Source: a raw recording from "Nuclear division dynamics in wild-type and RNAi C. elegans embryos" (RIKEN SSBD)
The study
A collection of 3D time-lapse recordings of early C. elegans embryos, either wild type (N2) or with one gene silenced by RNAi, made to measure nuclear division dynamics.

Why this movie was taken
It is one recording of many, and was not chosen for what it shows, so it may be uneventful. The embryo was treated with RNAi against C35D10.13; the record does not say what this gene does or how well it was silenced. Imaging is label-free DIC: there is no fluorescent marker, and grey levels show optical relief, not the amount of any molecule. The six panels are six focal planes of the same embryo, 3.5 µm apart, in reading order, so a nucleus can pass from one panel to the next. Scale 0.158 µm per pixel. There are 179 frames, 40 s apart, from 0 to 118.7 min; time since fertilisation is not recorded. Anterior is not marked. Each frame was shrunk and divided by its median brightness, so overall brightness changes cannot be read. 26 frames are missing and appear black; these are gaps in the copy, not events. Anything between or outside the six planes may be missed.

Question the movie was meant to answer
When and where do nuclei divide in this embryo, and does the timing or arrangement differ from wild type?

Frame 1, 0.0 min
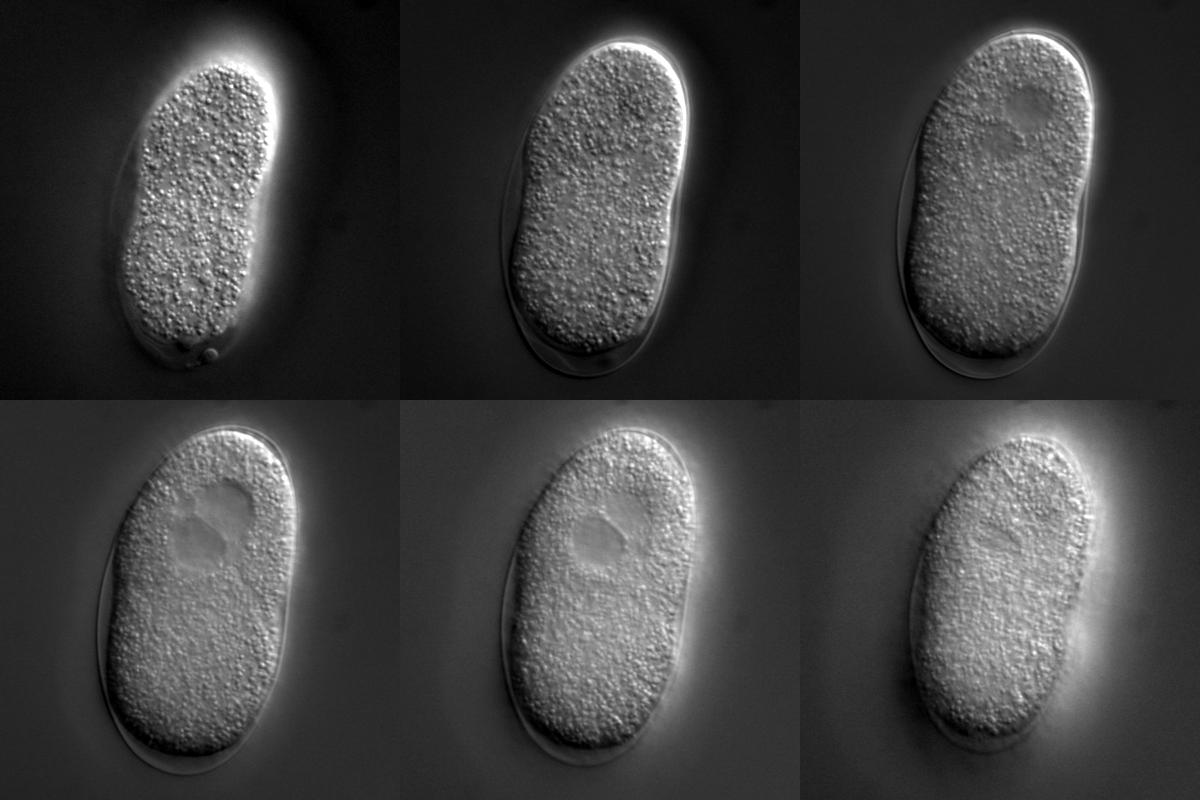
This is a one-cell C. elegans embryo, a fertilised egg inside its shell, at about the moment its two parental pronuclei meet. Each is a smooth disc because it excludes the yolk granules that roughen the cytoplasm in DIC. They press against each other in the middle planes, well off-centre, with no sign of a spindle. Two small bodies at the opposite end are probably polar bodies. These usually mark the anterior, so the meeting place is probably posterior, as in wild type. The pronucleus nearer the middle would then be maternal and the one nearer the pole paternal. The shallow waist is probably the pseudocleavage furrow, made by cortical actomyosin as the embryo polarises, rather than a division.

In wild type, sperm-derived centrosomes nucleate microtubules along which dynein draws the maternal pronucleus to the paternal one. The pair then centres and rotates, the envelopes break down, and PAR polarity biases pulling on the spindle, yielding a larger anterior AB and smaller posterior P1 that divide out of step. The recording tests whether silencing C35D10.13 alters these positions or times. So far pronuclear formation and meeting have succeeded, and nothing looks clearly abnormal, though knockdown strength is unknown.

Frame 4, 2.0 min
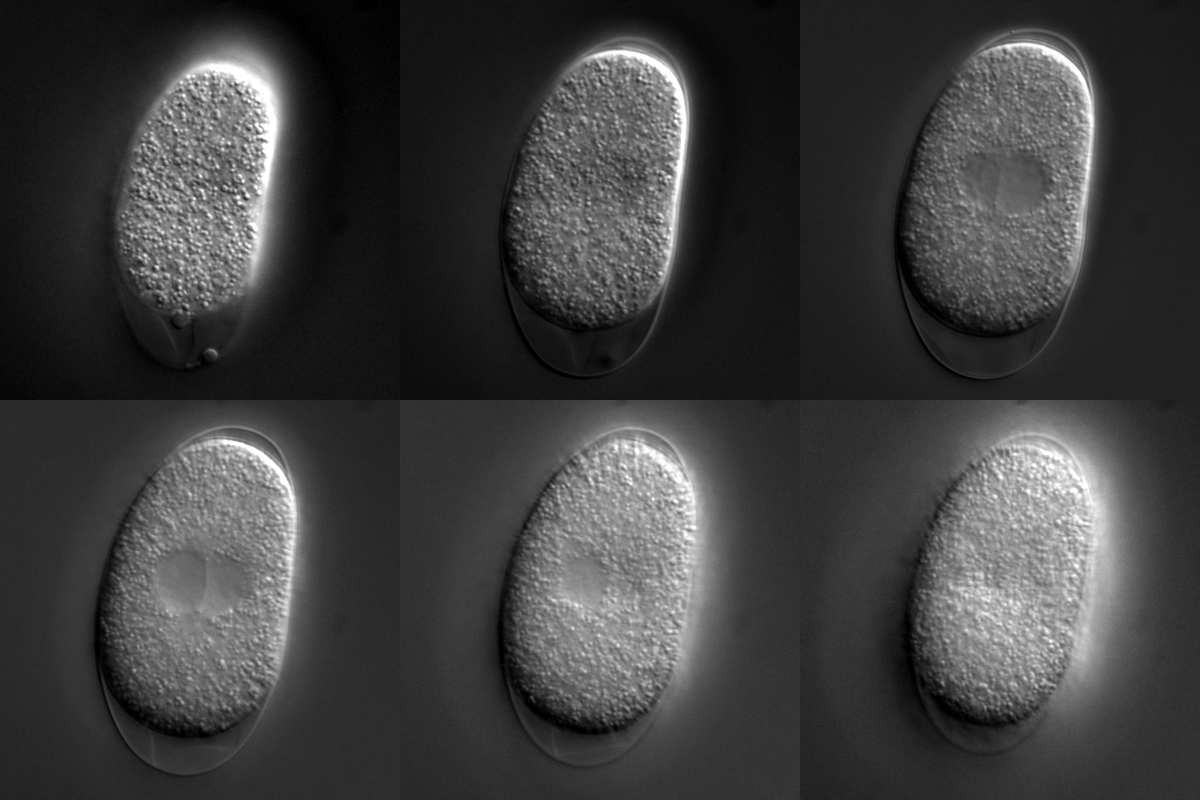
The pronuclear pair has centred and rotated, positioning the future spindle. The pronuclei travel together from the posterior third to about mid-cell, mostly by 1.3 min, then almost stop. As they move they turn from oblique to side by side across the cell, bringing their shared boundary parallel to the long axis. In wild type the two centrosomes sit at opposite edges of that boundary, so here they probably now lie along the long axis, pulled there by dynein acting on microtubules. Both discs stay smooth and the boundary is still visible at 2.0 min, so the envelopes have not clearly broken down.

The waist has gone without dividing the cell, which supports pseudocleavage; cortical actomyosin has probably relaxed there. The cell also rounds up, widening the fluid-filled gap at the presumed anterior. One polar body stays near the shell while the other stays near the cell surface, supporting that anterior assignment. Centring and rotation therefore look intact under this RNAi.

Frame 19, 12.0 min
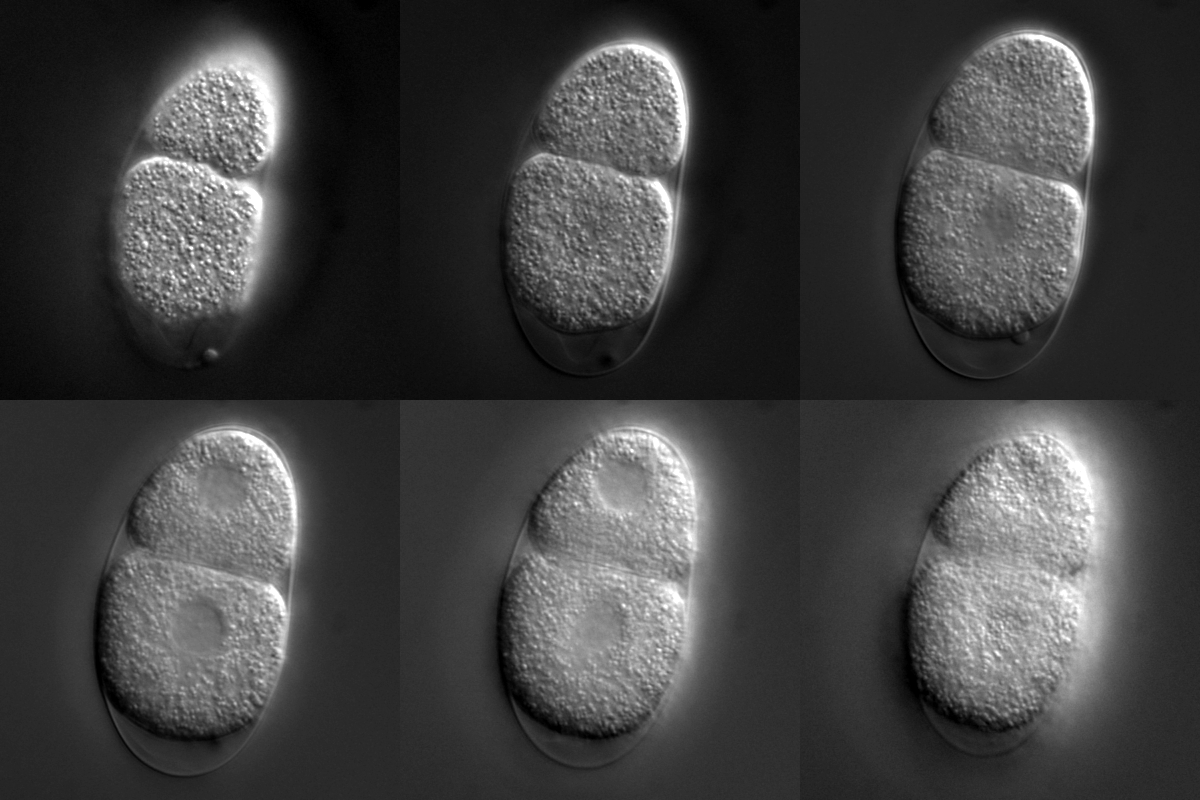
The zygote has completed its first mitosis, dividing unequally into two cells with one nucleus each. The pronuclear discs are gone by 4.0 min, so their envelopes have broken down and yolk is no longer excluded by two smooth spheres. By 5.3 min granule-poor zones extend along the long axis toward both poles, as expected for asters of an elongating anaphase spindle, and confirming the inferred centrosome alignment. A furrow is deep by 6.7 min, probably an actomyosin ring placed by midzone and astral microtubule signals.

The boundary already crosses the middle planes at 8.0 min, when small nuclei begin to re-form, and by 9.3 it separates the cells in every plane where it can be followed. Both nuclei are round by 10.0 and distinct at 12.0 min. The larger cell lies at the polar-body end, supporting that end as anterior and identifying AB, with P1 opposite. The inequality probably reflects stronger posterior pulling on the spindle under PAR polarity. One nucleus per cell argues against gross segregation failure, though small chromosome losses would be invisible. The first division looks wild-type-like; both cells are now in interphase.

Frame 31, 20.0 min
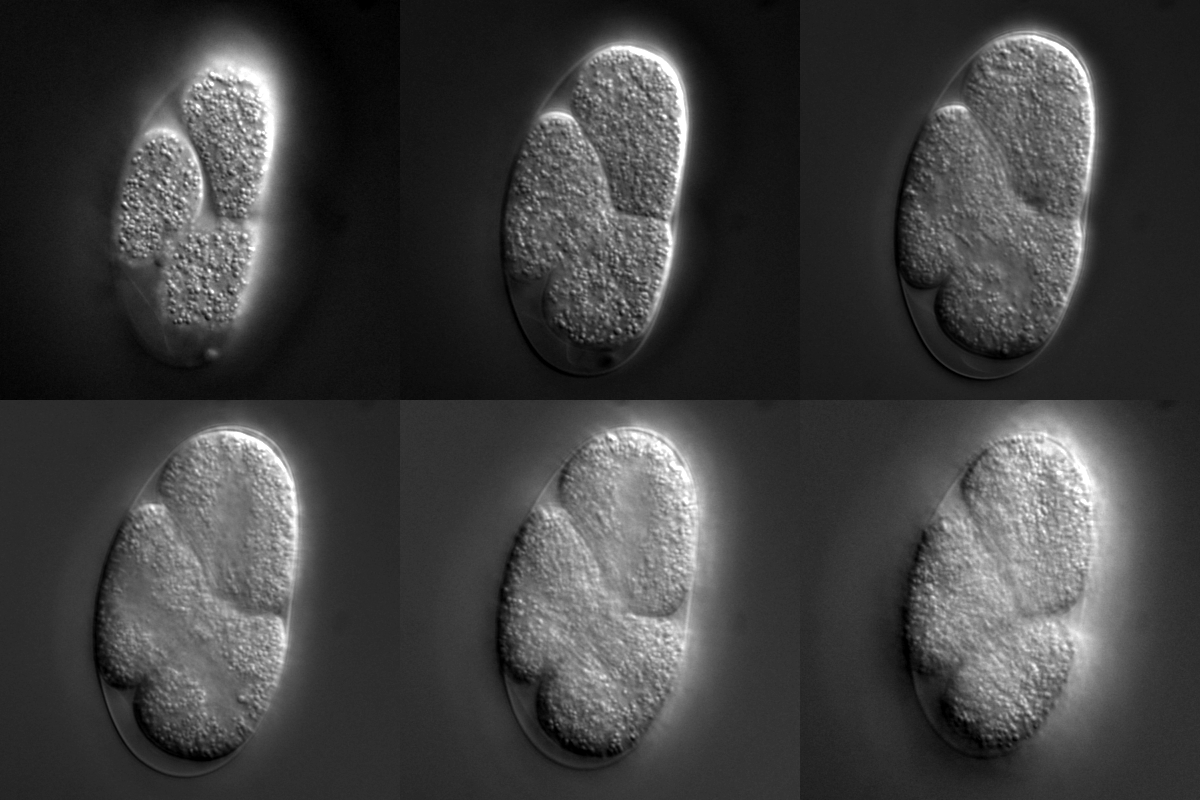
AB enters mitosis before P1, so the asynchrony set up by the unequal first division is present. Both nuclei remain round through 16.0 min. AB's disc is fading at 17.3 min, and by 18.7 min a granule-poor spindle region lies across the embryo while P1's nucleus is still distinct. P1's disc is gone by 20.0 min, replaced by an elongated clear zone along its long axis, probably its spindle. The lag is therefore about 1–3 min, close to the roughly 2 min of wild type. There, AB's larger size and greater supply of mitotic activators such as PLK-1 and CDC-25 contribute, while checkpoint kinases delay P1.

Between 18.7 and 20.0 min AB elongates and furrows, and its spindle swings oblique. In wild type this skew does not need spindle elongation against the shell; chiral counter-rotating actomyosin flow turns the whole dividing cell (PMC7394549), so the same force probably acts here, with the shell shaping the result. One forming daughter slides posteriorly beside P1, probably ABp, marking the future dorsal side; the other, probably ABa, stays anterior. The furrow is deep on one side but seems incomplete in the middle planes. Orthogonal spindle orientation and timing still look wild-type-like.

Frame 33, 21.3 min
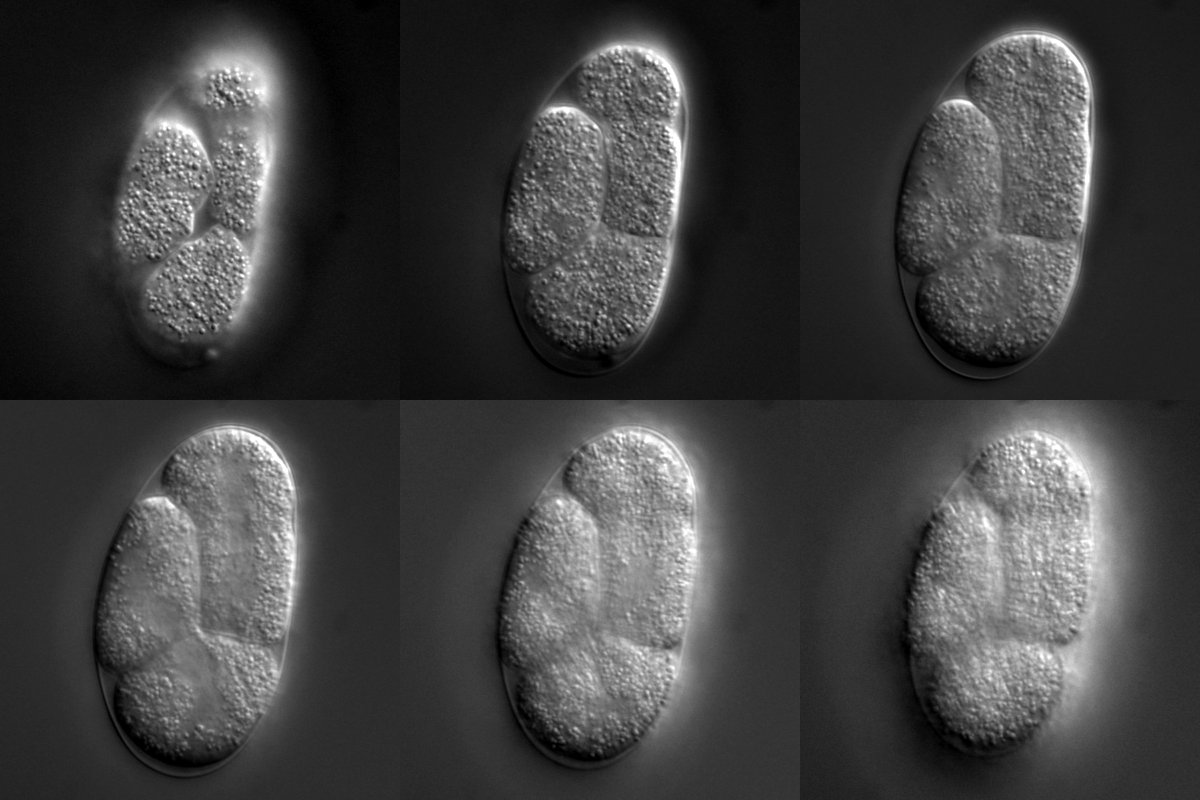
AB is finishing cytokinesis while P1 enters anaphase, about a minute or two behind. The AB daughters were still broadly continuous in the middle planes at 20.0 and 20.7 min. By 21.3 min a boundary runs between them in most planes, so the furrow has largely closed, though a narrow midbody bridge could remain unseen. Each daughter has a granule-poor area but no round nucleus yet, which fits telophase.

P1's clear zone has lengthened along the embryo's axis. P1 itself has pushed anteriorly against ABa, and its border with ABp has straightened, probably because anaphase elongation squeezes it between its neighbours and the shell. A notch near its posterior end at 21.3 min, with a granule-poor gap in the outermost plane, is probably the start of its furrow. Its off-centre position predicts a larger anterior EMS and smaller posterior P2, as PAR polarity produces in wild type. The sequence and spindle orientations still look wild-type-like.

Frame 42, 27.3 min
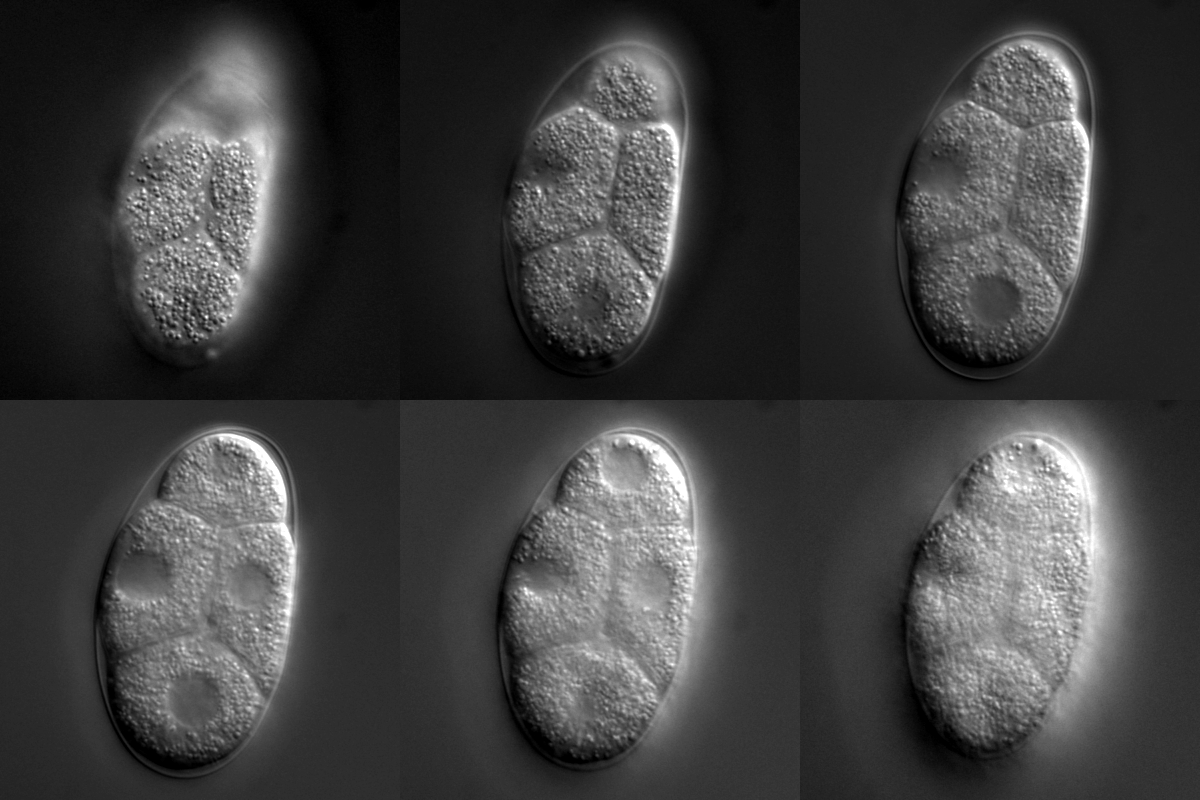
The embryo has completed its second round of division and is now a four-cell rhomboid in interphase. A boundary separates P1's daughters by 23.3 min, confirming the earlier notch as its furrow. The apparently smaller posterior cell is P2, with EMS between it and ABa, opposite ABp. The AB daughters rebuild their nuclei slightly ahead, preserving the lag: ABa has a distinct disc by 24.0 min, while those of EMS and P2 sharpen through about 25–27 min. Each cell ends with one smooth nucleus, its envelope excluding yolk and nuclear import probably swelling it.

The cells then press into a tighter fit, EMS's border with ABa slants, and P2 withdraws from the outermost plane. ABp touches P2 but ABa does not. In wild type, this contact lets P2's APX-1 activate GLP-1/Notch in ABp, while P2 sends Wnt and other signals to polarise EMS. The geometry permits both, but DIC cannot show signalling. The arrangement still looks wild-type-like under this RNAi.

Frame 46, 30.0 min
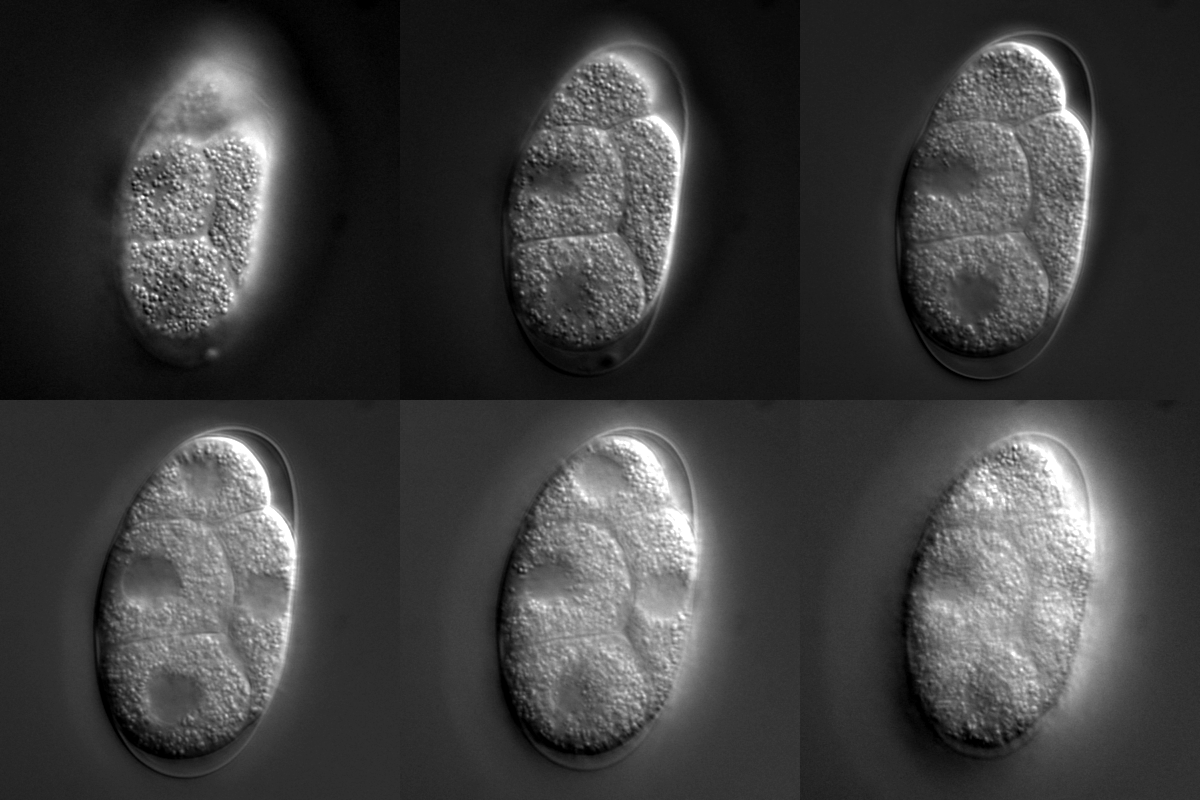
The four cells rearrange while still in interphase. Each keeps one yolk-free nucleus and none shows a clear spindle, so no division has been missed. From about 28 min, P2 slides toward the dorsal, ABp side, opening a gap at the ventral posterior shell, and its blurred outline reappears in the outermost plane after its earlier withdrawal. ABp becomes more convex and bulges into EMS, its border with ABa levels out, and EMS stretches forward along ABa's ventral flank. ABa also draws back from the anterior shell.

EMS's forward extension supports its identity and the dorsal–ventral assignment. Cortical actomyosin tension and cadherin adhesion probably drive the shift, with stiffer AB cells deforming softer EMS against the shell. In wild type, EMS likewise spreads under ABa while P2 leans dorsally. P2 still touches both ABp and EMS, so the contacts needed for Notch and Wnt signalling persist. EMS's nucleus lies near its outer ventral surface, probably because the cell has thinned. Nothing looks clearly abnormal.

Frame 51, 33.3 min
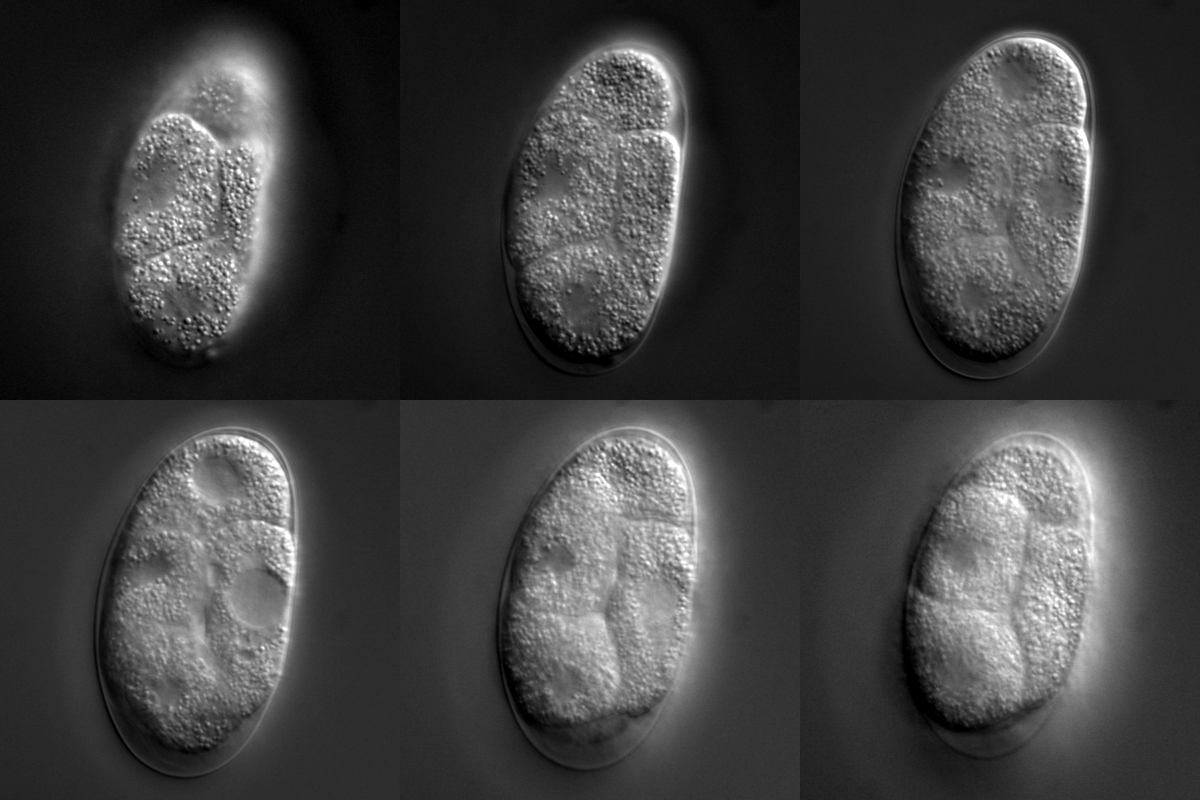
ABa and ABp begin the third round of division together while EMS and P2 wait, so the lag of the P1 lineage persists. Both AB nuclei lose their smooth outlines from about 31.3 min, indicating envelope breakdown. By 33.3 min the AB cells have granule-poor zones in both upper and lower planes, and their shared border fades in the middle but sharpens at either face. They are therefore elongating through the stack in anaphase, probably with furrows parallel to the imaging plane; completed cytokinesis is not visible.

That axis is the embryo's left–right axis, as in wild type. In the last plane, the ABa–ABp border lies farther posterior and ABa pulls back from the anterior shell, suggesting a spindle skew. In wild type, cortical actomyosin flow drives this skew, putting left daughters anterior and first breaking left–right symmetry.

EMS and P2 keep round nuclei. P2 moves back ventrally and nearly closes the gap, probably pushed by ABp, so that gap was transient.

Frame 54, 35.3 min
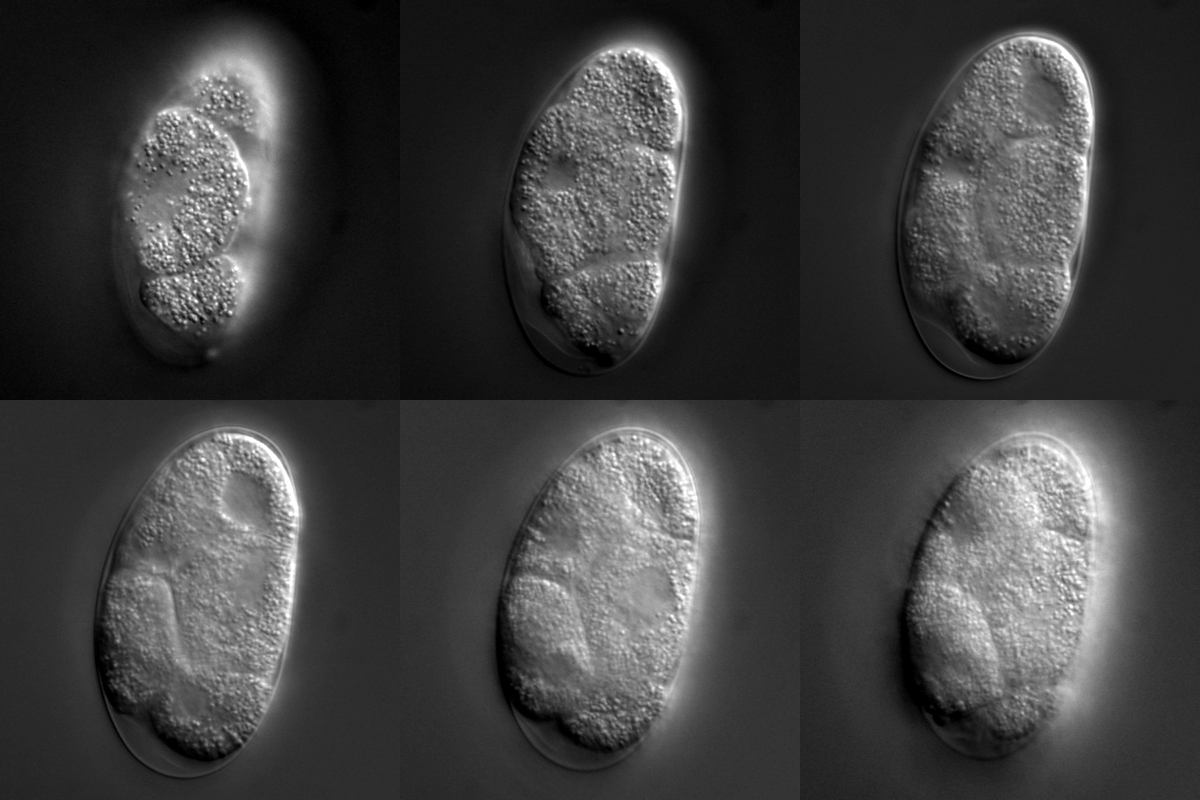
The embryo is reaching the six-cell stage as chiral skewing separates each AB pair not only left–right but along the anterior–posterior axis. By 34.7 min ABa's daughters are divided by a dorsal-anterior notch: the one in the upper planes holds the anterior pole, while the lower one lies dorsally and farther back. ABp's daughters show the same offset, though their shared border is not resolved, so cytokinesis is unconfirmed. If panel order runs toward the slide, the upper daughters are left, giving the wild-type handedness.

ABp's upper daughter also spreads ventrally, displacing EMS from the outermost plane; EMS's nucleus moves about one plane deeper. Chiral actomyosin flow, plus confinement by the shell, probably drives this.

EMS and P2 have still not divided, preserving the lineage lag. EMS's nucleus looks smaller and fainter, perhaps nearing mitosis. P2's nucleus shifts ventrally toward its EMS border, as germline nuclei often do before dividing. Nothing looks clearly abnormal.

